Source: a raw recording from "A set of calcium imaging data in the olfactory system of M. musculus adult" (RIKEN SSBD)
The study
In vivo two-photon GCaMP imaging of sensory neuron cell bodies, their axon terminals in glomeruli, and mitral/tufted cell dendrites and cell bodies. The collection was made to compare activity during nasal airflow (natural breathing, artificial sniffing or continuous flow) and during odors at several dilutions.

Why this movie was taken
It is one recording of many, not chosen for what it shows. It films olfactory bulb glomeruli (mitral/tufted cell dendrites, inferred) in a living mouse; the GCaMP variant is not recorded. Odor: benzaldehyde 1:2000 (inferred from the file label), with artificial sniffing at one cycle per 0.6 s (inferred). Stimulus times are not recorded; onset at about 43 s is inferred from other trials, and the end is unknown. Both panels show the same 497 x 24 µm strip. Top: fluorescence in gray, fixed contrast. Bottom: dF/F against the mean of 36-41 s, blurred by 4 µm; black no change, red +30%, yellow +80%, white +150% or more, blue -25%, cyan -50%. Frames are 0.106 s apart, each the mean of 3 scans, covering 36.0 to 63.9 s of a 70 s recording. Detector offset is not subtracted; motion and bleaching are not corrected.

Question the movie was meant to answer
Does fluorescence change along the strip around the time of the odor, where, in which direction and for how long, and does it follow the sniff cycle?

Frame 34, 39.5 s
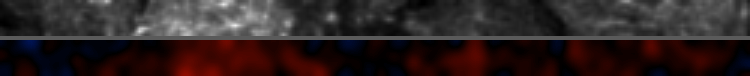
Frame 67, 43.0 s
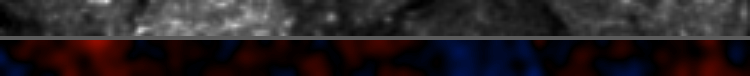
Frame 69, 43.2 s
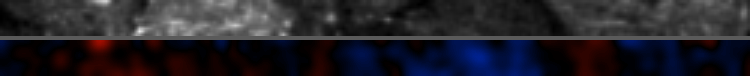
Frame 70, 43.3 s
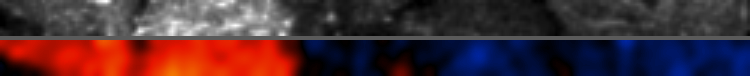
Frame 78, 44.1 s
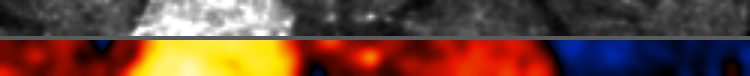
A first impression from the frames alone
Odor pulls apart the sniff phases of tufts that crest together at rest. Seen, from the notes' traces: the brightest and fibrous tufts crest within about 0.03 s of each other at rest. During the response the brightest crests about 0.1 s earlier and the fibrous region about 0.1 s later, and this order lasts well past the first response. Known: odors can shift mitral/tufted timing within the sniff. Inference: stronger or faster receptor drive advances one tuft and slower drive or inhibition delays another, so one odor reorders neighbouring glomeruli around a shared airflow rhythm. The brightest tuft kept its advanced phase even while suppressed, so phase may carry information separately from mean level.

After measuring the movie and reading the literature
One odor shifts sniff timing of neighbouring glomeruli oppositely
In one recording from a mouse's smell center, two patches that brighten almost together with each artificial sniff were pulled about a fifth of a second apart during an odor, while an airflow increase left them together; this appears to be the odor timing shift that the study behind the recording was about.

Each glomerulus pools input from one receptor type, and its mitral and tufted dendrites brighten with every sniff even without added odor. The question was whether an odor changes when, within the sniff, neighbouring tufts brighten. The test that matters most, a repeat of the odor, could not be run: there is one odor trial. Nor could the cause be tested, since receptor terminals, other dilutions and the pump record are missing.

Within that trial the effect is clear. All regions share a 0.6 s rhythm at rest. The brightest and fibrous tufts then crest 24 ms apart; dim and left crest 54 to 113 ms earlier, so the claim of a common crest holds for three regions only. In the odor, the brightest tuft moves 82±6 ms earlier, while fibrous and far right move about 115 ms later and dim 73 ms later. Brightest and fibrous stay 190-237 ms apart in 6 of 6 windows. Three of five rhythmic regions are delayed; the clear advance rests on one tuft. The order lasts, but the phases are not fixed: the advance shrinks from 124 to 69 ms.

The same strip with increased airflow is the control. Brightest and fibrous stay within 31 ms in 15 of 15 windows, although all regions shift 10 to 35 ms later together. Averaging and sampling of the raw scans produce false shifts of at most 28 ms in simulation. In-plane motion is negligible. Subtracting neighbours does not remove the advance, and plausible indicator kinetics span at most 64 ms. Axial motion and axial spill-over were not measured.

The first reader's remark that phase outlasts mean level is right with a limit. The brightest tuft keeps an early rhythm while its mean is about a third below rest. At about 55.4 s, when other tufts show an apparent odor-off change, the rhythm collapses. This suggests replacement of an airflow rhythm by an odor-locked one. Against it, a faint early rhythm appears near 60 s, and fibrous and dim do not return to their resting phases. Fast receptor drive, slow drive and inhibition remain untested causes.

The phenomenon is not new. The recording almost certainly belongs to Iwata, Kiyonari and Imai (Neuron 2017), 'Mechanosensory-based phase coding of odor identity in the olfactory bulb' (citation seen), which could not be opened. From memory, its abstract reports odor phase shifts and airflow-invariant phase. The nearest paper opened, PMC7378796, covers sniff-locking but not opposite odor shifts. The finding is real in this trial and is the expected result of the experiment.

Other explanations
1. Processing (3-scan averaging, 5.7 samples per cycle, excerpt, trend fit): about 2%. Simulated constant-phase signals with measured amplitude and residual noise gave false shifts of 0±7 ms (brightest) and 0±8.5 ms (fibrous), maximum 28 ms in 500 runs each. Other detrends agree.
2. Sniff-locked motion: about 3%. In-plane negligible; axial motion not measured, but the left tuft's rhythm falls from 8.3% to about 1%, which tissue motion would not do.
3. Clock change: about 2%. Cannot give opposite shifts.
4. Spill-over into the dimmed brightest tuft: about 5%. Its amplitude 0.0132 exceeds gap 0.0029 and left 0.0012. Subtracting scaled copies of any region leaves shifts of -94 to -130 ms, and no positive mix of left, dim, fibrous and right reproduces it (residual 83%). Axial spill-over not excluded. Against me: gap shares its crest.
5. Indicator kinetics varying with level: about 5% as whole cause, plausible as part. First-order lag spans 96 ms (tau 0.15 s) to a limit of 150 ms; with a 50 ms rise, 123 to 187 ms for decay 0.1-1 s. That range, at most 64 ms, is less than +114 or -82. The brightest is early both when bright and when dark. The gradual drifts within the odor could be kinetic.
6. Mixed populations: late (mitral) dendrites silenced, early (tufted) ones left. A mechanistic variant of the best explanation, about 20-25% for the brightest tuft; the mean signal cannot separate it.

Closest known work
Iwata et al. 2017 (no PMC id, not opened): inferred source; by title the same phenomenon and preparation.
Nearest opened: PMC7378796 (passages read). Same: sniff-locked GCaMP signals in bulb neurons, attributed to Iwata for population averages; phase advance of sensory input with faster artificial airflow; calcium delay of 75-100 ms. Differs: passages read do not show an odor moving neighbours in opposite directions. What is left beyond it is already named by the Iwata title.
PMC13116878 (passages read): cites Iwata for airflow responses in about half of glomeruli at axons and 80% at mitral dendrites. No odor phase.
PMC6597857 (passages read): artificial inhalation, two-photon; seeing suppression depends on baseline. No rest-versus-odor phase comparison in passages read.
PMC8578712 (passages read): mitral/tufted suppression survives GABA-B blockade, attributed to feedforward inhibition. No opposite phase shifts in passages read.
PMC12236928 (passages read): cells of early glomeruli excited, of later ones mostly inhibited. Latency, not shift of a resting rhythm.
PMC3610170 (queried, no matching passage).

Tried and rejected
Frequency mismatch: 1.6667 and 1.672 Hz tried; single-region phases drift, order does not. Clipping: pixels removed, no change. Trend artefact: other detrends agree. Averaging and sampling: simulated, at most 28 ms. In-plane motion: negligible. Neighbour spill-over: subtraction and mixing fail to remove the shift. Kinetics: one- and two-stage ranges too small. Withdrawn from my first draft: 'silent for at least 8 s', 'stable' advance, and '20-35 standard errors' (about 20). Phase of the left tuft in odor: not used, near noise. Unavailable: repeats, other odors, terminals, raw scans, pump record.

